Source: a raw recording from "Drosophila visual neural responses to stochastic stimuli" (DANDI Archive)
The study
The authors change ion channel expression in single cell types of the fly motion-detection circuit to ask how the timing of excitatory and inhibitory inputs affects the speed tuning of the direction-selective cells T4 (light edges) and T5 (dark edges).

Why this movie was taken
It is one of many recordings, from a female genetic control going by its label (T4T5_GC6f_CT1: CT1 driver, no manipulation), for comparison with manipulated flies. Two-photon imaging (930 nm) of the optic lobe of a living fly; T4 and T5 express GCaMP6f, brighter when calcium rises. Left: fluorescence, fixed contrast. Right: dF/F against each pixel's 25th percentile in this clip, black -89.8%, white +570.5%, dim pixels damped. The clip covers 0 to 59.69 s, the first 780 of 12762 raw frames, 4 averaged per frame (about 0.31 s, taking 13 Hz as correct), 1 px smoothing. Stimuli were used in the session, but their content and timing here are not stored. Scale and orientation are unknown; no structures are labelled. Frames appear already motion-corrected; 55 raw frames were shifted back, so black margins and jumps can be artefacts. Horizontal stripes or uniform flicker are probably stray stimulus light. Bleaching is uncorrected.

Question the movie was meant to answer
Does calcium in control T4 and T5 neurons change during the session, and if so, when and where?

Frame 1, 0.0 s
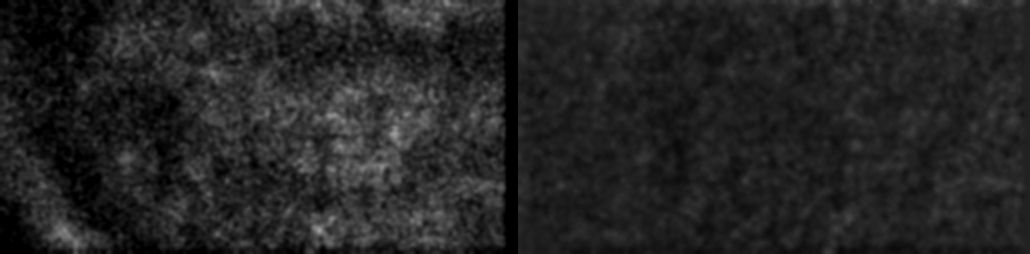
T4 and T5 are the first strongly direction-selective neurons in the fly's motion pathway. From other work, T4 dendrites in the medulla collect light-edge signals and T5 dendrites in the lobula collect dark-edge signals, each from inputs that excite or inhibit at different points and delays. CT1, a wide-field, probably GABAergic cell whose terminals act almost independently in each column, supplies some of that inhibition. Motion in the preferred direction lets excitation build before inhibition arrives, so the cell depolarises and calcium enters. T4 and T5 axons then carry the signal to four lobula plate layers, one per preferred direction. The study shifts these timings by altering channels in single input types; this fly, with the CT1 driver but no manipulation, shows how the intact circuit behaves.

At this moment the T4 and T5 processes are near their resting calcium level. GCaMP6f outlines a dim, patchy neuropil with darker gaps and a brighter strip along one edge, probably separate neuropils or layers, perhaps including the lobula plate. dF/F is close to zero almost everywhere, so the brighter patches more likely mark denser processes or more indicator than active cells. The fine speckle is mostly photon noise, and weak activity could hide in it.

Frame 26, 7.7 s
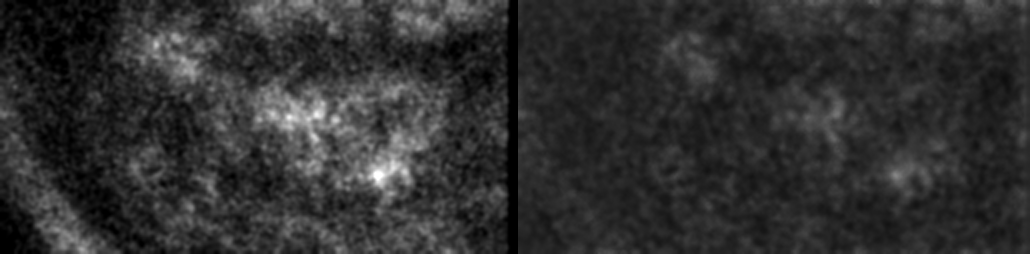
Calcium has now risen in three separate groups of T4 and T5 processes, after about seven seconds near rest. GCaMP6f stays close to baseline through 7.1 s. The group nearer the edge strip brightens first, by 7.4 s, and by 7.7 s a central group and a compact spot farther into the neuropil have joined it, the spot most strongly. Each step takes about 0.3 s, consistent with depolarisation opening voltage-gated calcium channels.

The neuropil between the patches and the bright edge strip barely change, and the background light has hardly begun to rise, which argues against stray stimulus light or a whole-field shift. Each T4 or T5 cell samples only a few neighbouring columns, and the neuropils are retinotopic. The patches are therefore probably neighbouring cells driven by motion their subtype prefers, while the others receive poorly timed or opposing input. They could also be the dendrites and axons of the same cells in different neuropils. Without stimulus timing, spontaneous activity remains possible.

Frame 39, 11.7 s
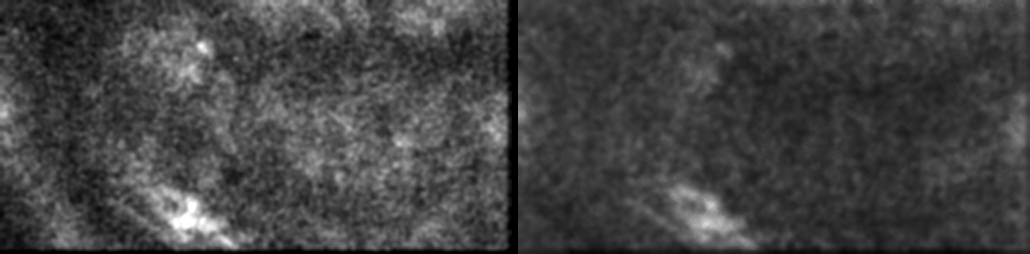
Calcium activity passes from one group of T4 and T5 processes to another instead of rising throughout the neuropil. The compact spot that was strongest at 7.7 s is still bright at 8.0 s and nearly back to baseline by 8.3 s, just as the central group peaks. The central group then falls over about 1.5 s, leaving a small spot that strengthens again at 10.2 s and lasts until about 11.1 s. That outlasts the usual GCaMP6f decay, so calcium probably kept entering or cleared slowly there. A small group nearby brightens briefly around 9.8 s.

From 11.4 s a different, elongated group beside the edge strip responds strongly, having been near baseline at 11.1 s, and its centre has moved a little along the strip by 11.7 s. Local drive reaching different retinotopic positions or direction-preferring subtypes in turn would explain this handover. The strip and the gap beside it also change appearance, so tissue movement may contribute.

From about 8.5 s the background climbs everywhere, including the unlabelled gap, as stray stimulus light would make it; the uniform dF/F rise is therefore not calcium. The other control flies show the same climb at this point in the session, so these cells were probably seeing a screen that was brightening.

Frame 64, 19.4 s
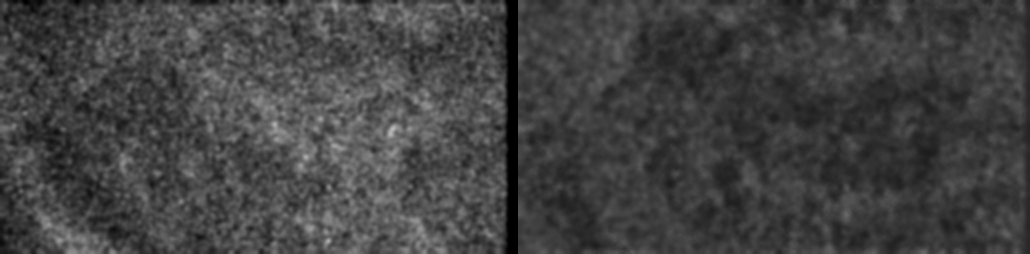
Calcium passes to a small central group of T4 and T5 processes, then the neuropil returns to near rest. The elongated group beside the edge strip fades in stages while its bright part moves along the strip, weak by 12.3 s and gone by 12.6 s. The central group starts at 12.3 s, peaks at 12.6 s, and has mostly faded by about 13.8 s while the surrounding anatomy looks ordinary. Graded loss in one place and onset in another fit calcium clearance and new local entry better than one displacement of the tissue, although a small shift may have removed the other bright patches. Other control flies also respond most strongly around 12 to 13 s, so visual drive is likelier than spontaneous activity.

The background light reaches a plateau near the peak of the central response and then stays high, lifting dF/F across the field without any calcium change. From 14.2 to 19.4 s no group clearly responds. A bright but unmoving display would explain this quiet, since T4 and T5 need moving edges, though non-preferred or weak drive is not excluded.

By 19.4 s the dense processes at the opposite margin and the strip look fainter, and dF/F falls in scattered patches. This more likely reflects a small focus shift than inhibition lowering calcium.

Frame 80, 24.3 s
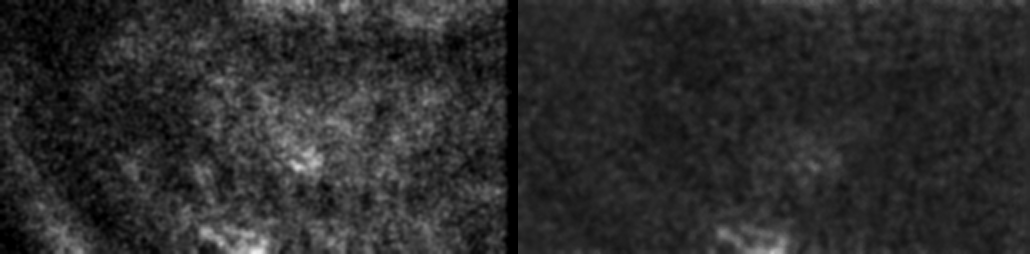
Calcium rises strongly but briefly in T4 and T5 processes beside the edge strip, and the activity then travels along the same arc. These cells stay near rest until 22.8 s. At 23.1 s GCaMP6f brightens in a compact spot, which peaks at 23.4 s with weaker spots strung along a line roughly parallel to the strip. By 23.7 s the brightest group lies farther along that line, and by 24.3 s farther still, at the neuropil's margin, while the first spot is almost gone. The central group rises modestly from 23.4 s.

The anatomy stays matched throughout, so local calcium entry and fast clearance explain the sequence better than movement. Successive positions within about 1.2 s give it one direction, the same in which the elongated group moved at 11.4 to 12.3 s. An edge crossing neighbouring retinotopic columns would drive such a sequence.

The background light has been falling in steps since about 21 s, and the dimming also reaches unlabelled tissue, so it is stray light, not inhibition. Other control flies dim and respond at the same time, which makes visual drive likelier than spontaneous activity. A darkening display would suit T5, though nothing here identifies the cell type.

The dense processes at the opposite margin reappear by 20.3 s and fade again by 22.8 s, supporting the focus-shift reading.

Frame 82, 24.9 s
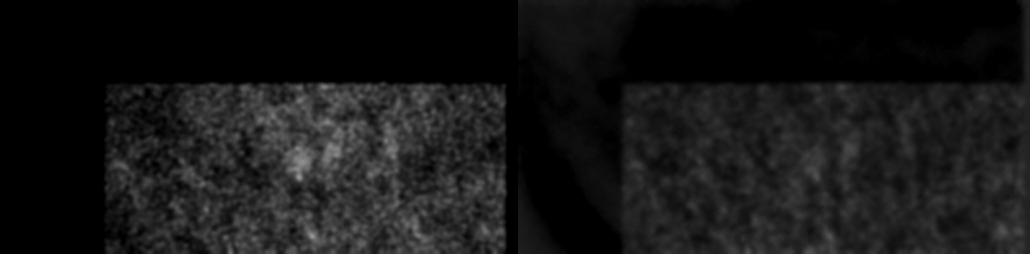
T4 and T5 show no secure new calcium response here, because the tissue probably moved, or the correction failed, just as the last response was ending. Much of the neuropil, including the edge strip and the opposite margin, falls outside the corrected frame by 24.9 s. Its apparent drop in dF/F there is missing data, not inhibition.

The group at the neuropil's margin that was bright at 24.3 s is much weaker by 24.6 s, when shifted and unshifted frames seem to be mixed, and is not recognisable by 24.9 s. Ending depolarisation and calcium clearance may contribute, but displacement could explain the loss just as well.

The central group keeps a modest GCaMP6f signal near its earlier place, now as two neighbouring patches with little dF/F. If the alignment is right, these are probably the same processes near rest. The surrounding texture matches poorly, however, so different processes may be in view, perhaps after the fly or its brain moved.

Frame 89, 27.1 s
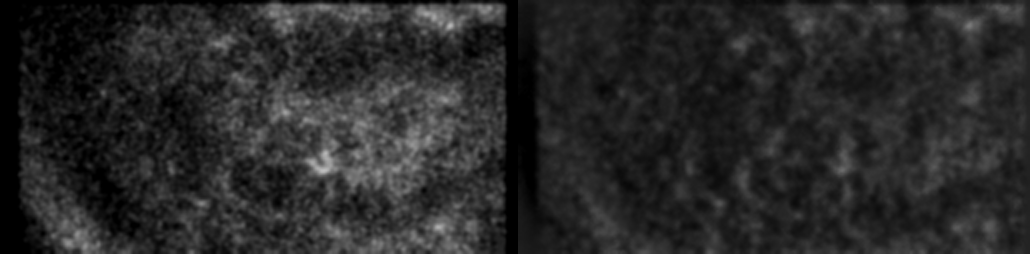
T4 and T5 return to view and calcium rises briefly in the central group as the tissue settles. At 25.2 s most processes are faint and poorly defined, so lost focus explains their low signal better than inhibition; the edge strip is clearer from 25.5 s.

By 25.8 s GCaMP6f brightens in the central group, as two spots matching the pair at 24.9 s. This match makes it likelier that the same processes were in view then. The pair peaks at 26.2 s, after the strip is already recognisable, and has mostly faded by 26.5 s. Its dF/F is then about as large as in the 7.7 s response, so brief calcium entry is likely, although recovering focus may have helped its onset. A small group farther along the neuropil follows the same course and weakens by 26.8 s.

Another central spot is bright at 26.8 s and gone by 27.1 s. At 27.1 s the small group is displaced by about the width of the new black margin, so alignment has slipped again. The opposite margin's reappearance probably reflects renewed movement or focus change, not activation. The background light is now low and steady, so nothing in the movie ties this response to a stimulus.

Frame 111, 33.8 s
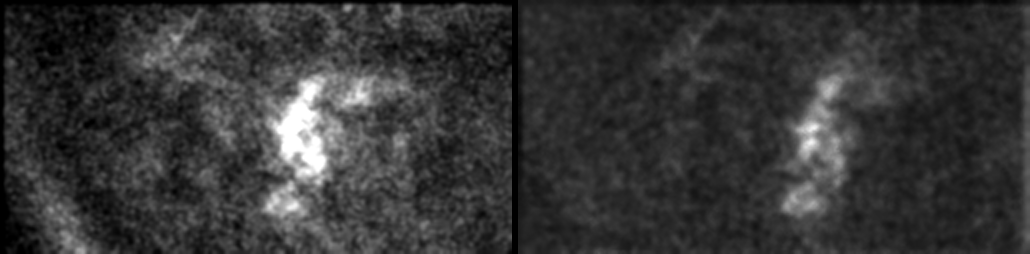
A continuous band of T4 and T5 processes is now strongly loaded with calcium, the most extensive response in these notes so far. Between 28.3 and 32.0 s the central group and the patch nearer the edge strip rise and fall several times. The strip itself also waxes and wanes, brightest at 30.8 s, so focus changes may explain part of that. From 32.3 s local responses as large as at 7.7 s follow one another while the strip holds its place: the central group at 32.3 s, a group farther from the strip at 32.9 s, then the central group again at 33.5 s.

By 33.8 s that last group has grown into a band running across the neuropil, with a separate spot at one end. Its dF/F has risen several-fold while neighbouring processes stay near rest, which argues for strong local calcium entry. Neighbouring columns in one layer, depolarised almost together by an extended edge, could produce this shape. The background light begins to rise with the band, and other control flies also respond strongly between 33 and 35 s, so visual drive is likelier than spontaneous activity.

The patch nearer the strip has faded, leaving a thin process, so the plane probably shifted slightly. Movement may have altered the band's outline, but is unlikely to explain its brightness.

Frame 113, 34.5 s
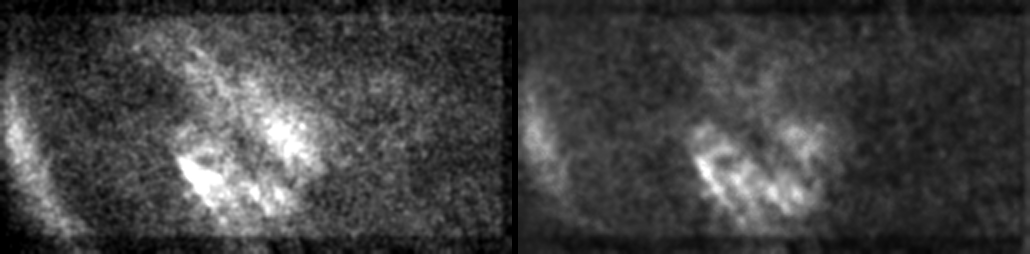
Calcium stays high in a local population of T4 and T5 processes, but the tissue is moving, so the plane is probably sampling different parts of it. By 34.2 s the core of the band is still bright, while its far end has faded and the separate spot at the other end has strengthened, with a weak extension toward the edge strip. By 34.5 s the core is dimmer, and a loop of processes on that side has several-fold higher dF/F.

Activity recruiting neighbouring columns, as a moving edge would, could explain this spread. However, the strip brightens and changes shape, a diagonal process appears, and wider black margins show that alignment shifted. Processes already loaded with calcium may therefore have entered the plane. Their high signal still favours real activity over resting indicator, but its order and direction are insecure. The far end's rapid fading may likewise be focus loss rather than calcium clearance, and the strip's rise is more likely movement than activation.

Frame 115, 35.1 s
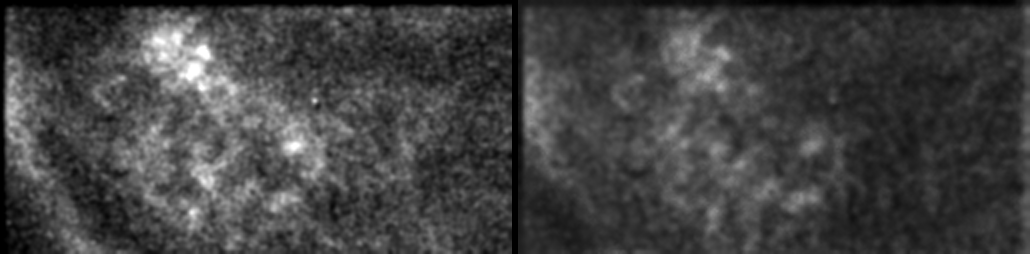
The strong calcium signal in the T4 and T5 loop is no longer visible, probably through some mix of clearance and the tissue moving out of plane. By 34.8 s the loop has thinned to separate strands and spots, and by 35.1 s only scattered, modest dF/F remains. Ending depolarisation could allow a fall this fast with GCaMP6f. However, the processes change shape as well as dim: a thin branch reaching toward the edge strip appears and is lost, a small ring appears in the gap, and the strip shifts and fades.

The core near the centre shrinks to a compact spot. Meanwhile a group at the neuropil's other end, along the earlier diagonal process, brightens by 34.8 s and stays bright. Activity passing to other columns is possible, but its dF/F is moderate, and denser processes moving onto pixels with a low baseline would look similar. The order therefore cannot be read as a travelling response.

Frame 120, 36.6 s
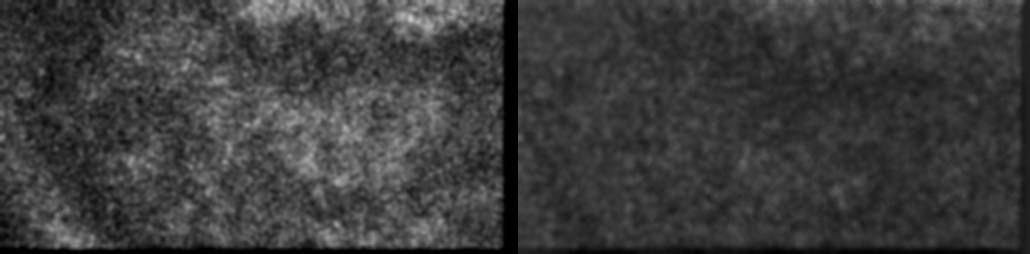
T4 and T5 show no lasting calcium response by 36.6 s: the last bright groups fade while the tissue keeps drifting, and the processes left in view are near rest. The group at the neuropil's far end is still bright at 35.4 s, weaker by 35.7 s and barely recognisable by 36.0 s, and the compact core near the centre fades on much the same schedule. A graded loss over less than a second fits GCaMP6f reporting calcium clearance after depolarisation ends.

However, the far-end group also changes shape as it fades, the small ring in the gap is lost by 35.4 s, and the edge strip shifts outward. The dense processes at the opposite margin reappear by 35.4 s and become clearer, with little dF/F, so the plane is probably moving into differently placed tissue rather than those cells activating. This strengthens the suspicion that movement helped create the far-end signal in my last note, although real activity there is not excluded.

The background keeps climbing, even in the unlabelled gap, as it did in the seconds after 8.5 s. The uniform rise in dF/F is therefore stray light rather than calcium, and the strong response fell early in this brightening.

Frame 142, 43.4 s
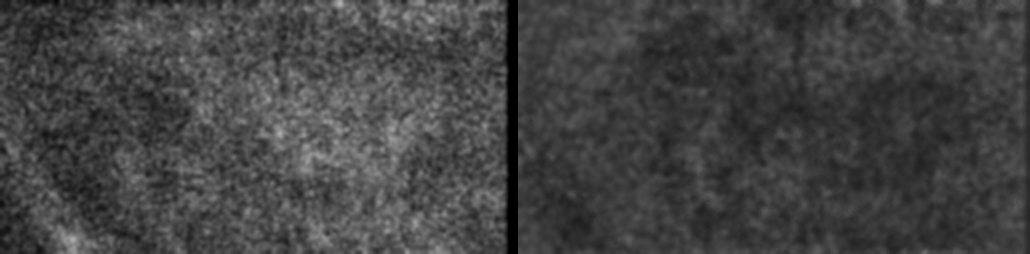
T4 and T5 stay near resting calcium through this interval, with no group showing a clear GCaMP6f response. The only candidate is a faint central spot that strengthens slightly at 42.5 s and is gone by 43.4 s. It appears as the opposite margin also brightens, so a small focus change could explain it.

The background light climbs until about 39 s and then holds a bright plateau, as it did from about 12.5 to 20 s, when the cells were also quiet. That lifts dF/F across the field without calcium. A bright display with no moving edge would leave T4 and T5 undriven, which is the simplest reading, and most other control flies are also quiet for most of this stretch. The quiet need not mean electrical silence. In other work, offset inhibition hyperpolarises T5 (PMC6917495), and voltage is converted nonlinearly into calcium (PMC8371135), so inhibition may leave little trace here.

The edge strip remains recognisable except at 40.9 to 41.2 s, when shifted and unshifted frames appear mixed and the dark border is missing data, not inhibition. Similar anatomy returns by 41.5 s. The opposite margin's dense processes become less distinct by 43.4 s, more likely through slow focus drift than falling calcium.

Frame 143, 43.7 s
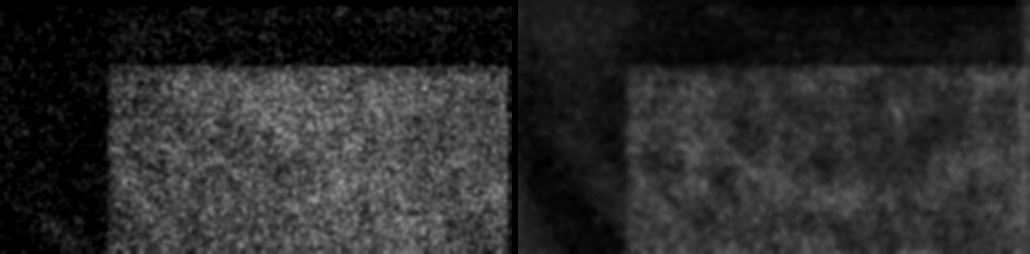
T4 and T5 show no secure calcium response here; the tissue probably moved abruptly, or the motion correction failed. By 43.7 s the edge strip and much of the neighbouring neuropil fall outside the corrected frame. The low dF/F there is missing data, not inhibition. A faint trace of the strip remains near its usual place, so frames with and without the large shift are probably averaged together.

The T4 and T5 processes still in view stay near rest: GCaMP6f is evenly dim, with only a thin diagonal process and a small spot slightly above baseline. Neither approaches the earlier several-fold responses. Both could be processes displaced onto pixels with a lower baseline, although weak calcium entry is not excluded. As at 24.9 s, a brief movement of the fly or its brain would explain this, but here no strong response preceded it, so such jumps need not accompany visible T4 and T5 activity.

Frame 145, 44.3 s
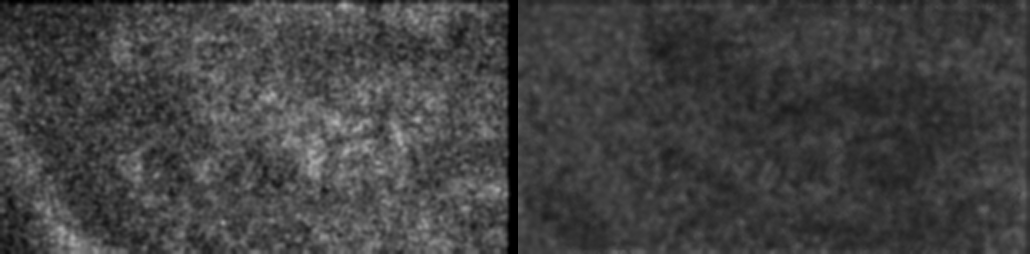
T4 and T5 processes return to view near resting calcium, so the jump at 43.7 s left no visible response behind. Shifted and correctly placed frames still seem to be mixed at 44.0 s. By 44.3 s the edge strip, the gap beside it and the main neuropil's texture are recognisable again, with dF/F nearly uniform and close to baseline. The apparent recovery along the strip is therefore the tissue or its alignment returning, not calcium entry.

The thin diagonal process and small spot noted at 43.7 s have lost their raised dF/F as alignment recovers, which supports displacement over weak activity. The brighter patches and short process now seen in the central neuropil have little dF/F, so they more likely mark dense or indicator-rich processes than depolarised cells.

Anatomy recovers within about 0.6 s, without the blurred phase seen at 25.2 s, so this was probably a brief movement or correction error rather than a lasting focus change.

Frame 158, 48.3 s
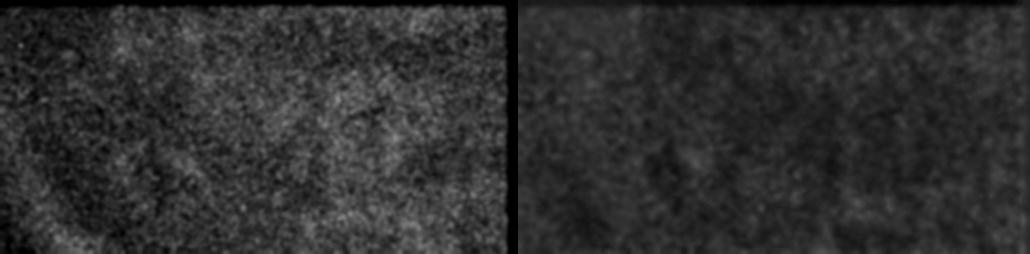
T4 and T5 processes show a brief, local calcium response beside the gap next to the edge strip, ending several seconds with little clear activity. Frames with different shifts are mixed again at 45.2 s, without a response. By 46.2 s GCaMP6f brightens in a ragged central cluster with a short branch, but dF/F rises only slightly and the cluster is gone by 46.5 s, so a small focus change could explain it.

At 46.8 s a short bright streak, roughly parallel to the strip, appears abruptly with several-fold dF/F, having been near baseline at 46.5 s. By 47.1 s it is weaker, with a thin tail reaching farther along the arc, and by 47.4 s only a trace is left. The strip and gap stay in place, so calcium entry is likelier than movement, followed by rapid clearance. The orientation recalls the spot and line at 23.4 s, but this streak lies farther from the strip, so it is probably neighbouring columns rather than the same ones.

The background light has been falling since about 45 s, as it was at 23.4 s, and other control flies dim and respond around 45 to 47 s. Visual drive, perhaps by a dark edge acting on T5, is therefore likelier than spontaneous activity. The continued field-wide dimming to 48.3 s is stray light, not inhibition.

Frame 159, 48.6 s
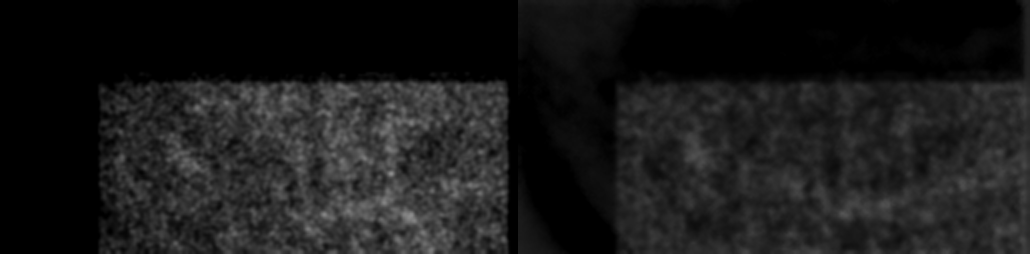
T4 and T5 show no secure new calcium response, because the tissue probably moved abruptly again, or the motion correction failed. By 48.6 s the edge strip, most of the gap beside it and one whole side of the neuropil lie outside the corrected frame. Their very low dF/F is missing data, not inhibition. Unlike at 43.7 s, no trace of the strip remains, so all the averaged frames were probably shifted alike.

The processes still in view stay near rest. The faint spot left by the 47.1 s response persists near its earlier place, and the coarse pattern of brighter and darker neuropil roughly matches 48.3 s, so alignment may be approximately right here. The spot looks slightly stronger, and a weak curved band is a little clearer in the main neuropil, but both have only modest dF/F. Residual calcium or weak entry is possible, though slight displacement or photon noise could look the same.

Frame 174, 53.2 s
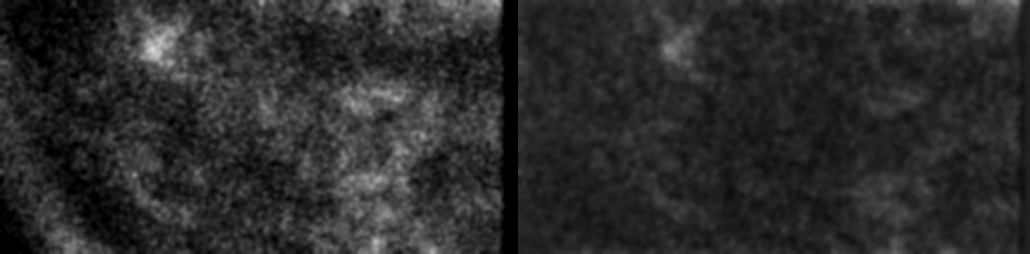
T4 and T5 respond again in separate local groups, after about three seconds near rest once alignment recovers. By 49.2 s the edge strip is back, and the weak spot and curved band of 48.6 s have lost their raised dF/F, so displacement explains those better than residual calcium. Alignment slips again at 50.8 to 51.1 s, hiding part of the strip. Faint spots between 50.2 and 51.7 s are too weak to count as secure activity.

At 52.0 s a group in the main neuropil, away from the strip, begins to brighten. By 52.3 s it and a second curved, ring-like group are loaded with calcium, having been near baseline at 51.7 s. The anatomy matches between these moments, so local calcium entry is likely. By 53.2 s both are reduced to weak patches, while a compact group nearer the strip is bright.

That handover is tentative. At 52.9 s the opposite margin flashes brightly while part of the strip falls outside the frame, so the tissue moved just before the compact group appeared. The background light is low and steady, and the other control flies are mostly quiet now, so spontaneous or movement-related activity fits at least as well as visual drive.

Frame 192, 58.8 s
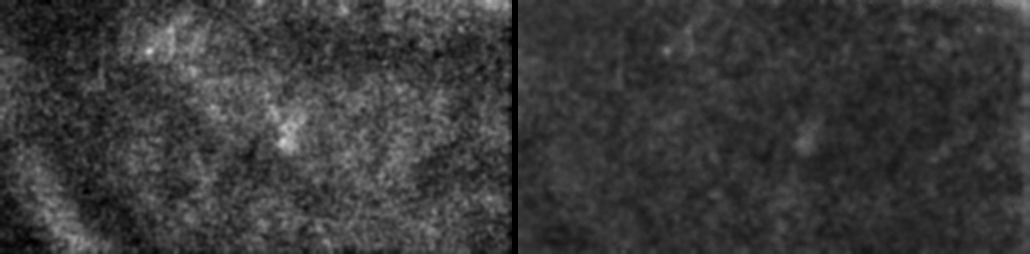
Calcium probably rises again in three separate groups of T4 and T5 processes, in turn, then falls at different rates. The compact group nearer the strip, noted at 53.2 s, is brightest at 54.2 s but lost by 54.8 s, when the whole field is blurred, and only faint at 56.0 s. It brightens again by 56.3 s and peaks at 56.6 s. A group farther across the neuropil and a central group have joined it by 56.9 s. All three remain bright at 57.8 s, when the central group narrows to a compact spot. By 58.8 s the far group has gone and the first is reduced to faint strands, while the central spot persists. Local drive to different columns or subtypes, ending at different times, would explain this, as would spontaneous activity. The background light starts to rise only at about 57 s, after the first two groups.

The opposite margin is bright at 55.1, 58.5 and 58.8 s, when groups are weak or lost, and dark at 56.9 and 57.8 s, when all three are bright. Focus drift therefore probably contributes to their coming and going. The central spot is an exception: it is strong at 58.5 s while the margin is bright, so focus alone does not explain it.

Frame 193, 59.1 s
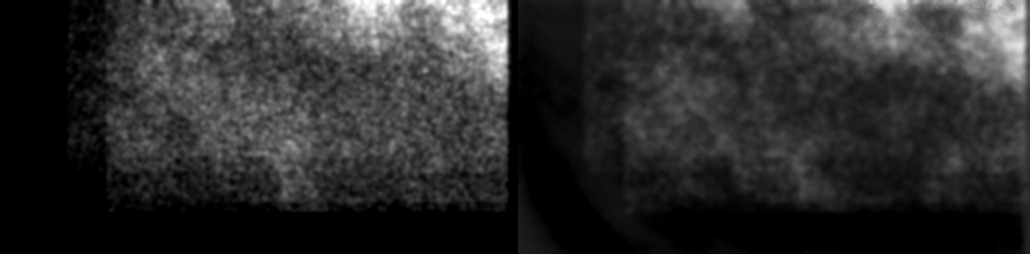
T4 and T5 show no secure new calcium response, because the tissue probably moved abruptly again, or the motion correction failed. By 59.1 s the edge strip, the gap beside it and a side of the main neuropil lie outside the corrected frame, so their very low dF/F is missing data, not inhibition. The stepped border suggests that the averaged frames were shifted by different amounts.

The opposite margin becomes much brighter and broader, with a several-fold rise in dF/F. GCaMP6f could report strong calcium entry there, but these dense processes have come and gone with focus before, and now brighten together with the jump. Indicator-rich tissue displaced onto low-baseline pixels is therefore the likelier cause.

The central spot is no longer recognisable. A diffuse patch lies a little farther into the neuropil, perhaps the same processes displaced and blurred, so whether their calcium has cleared cannot be judged.

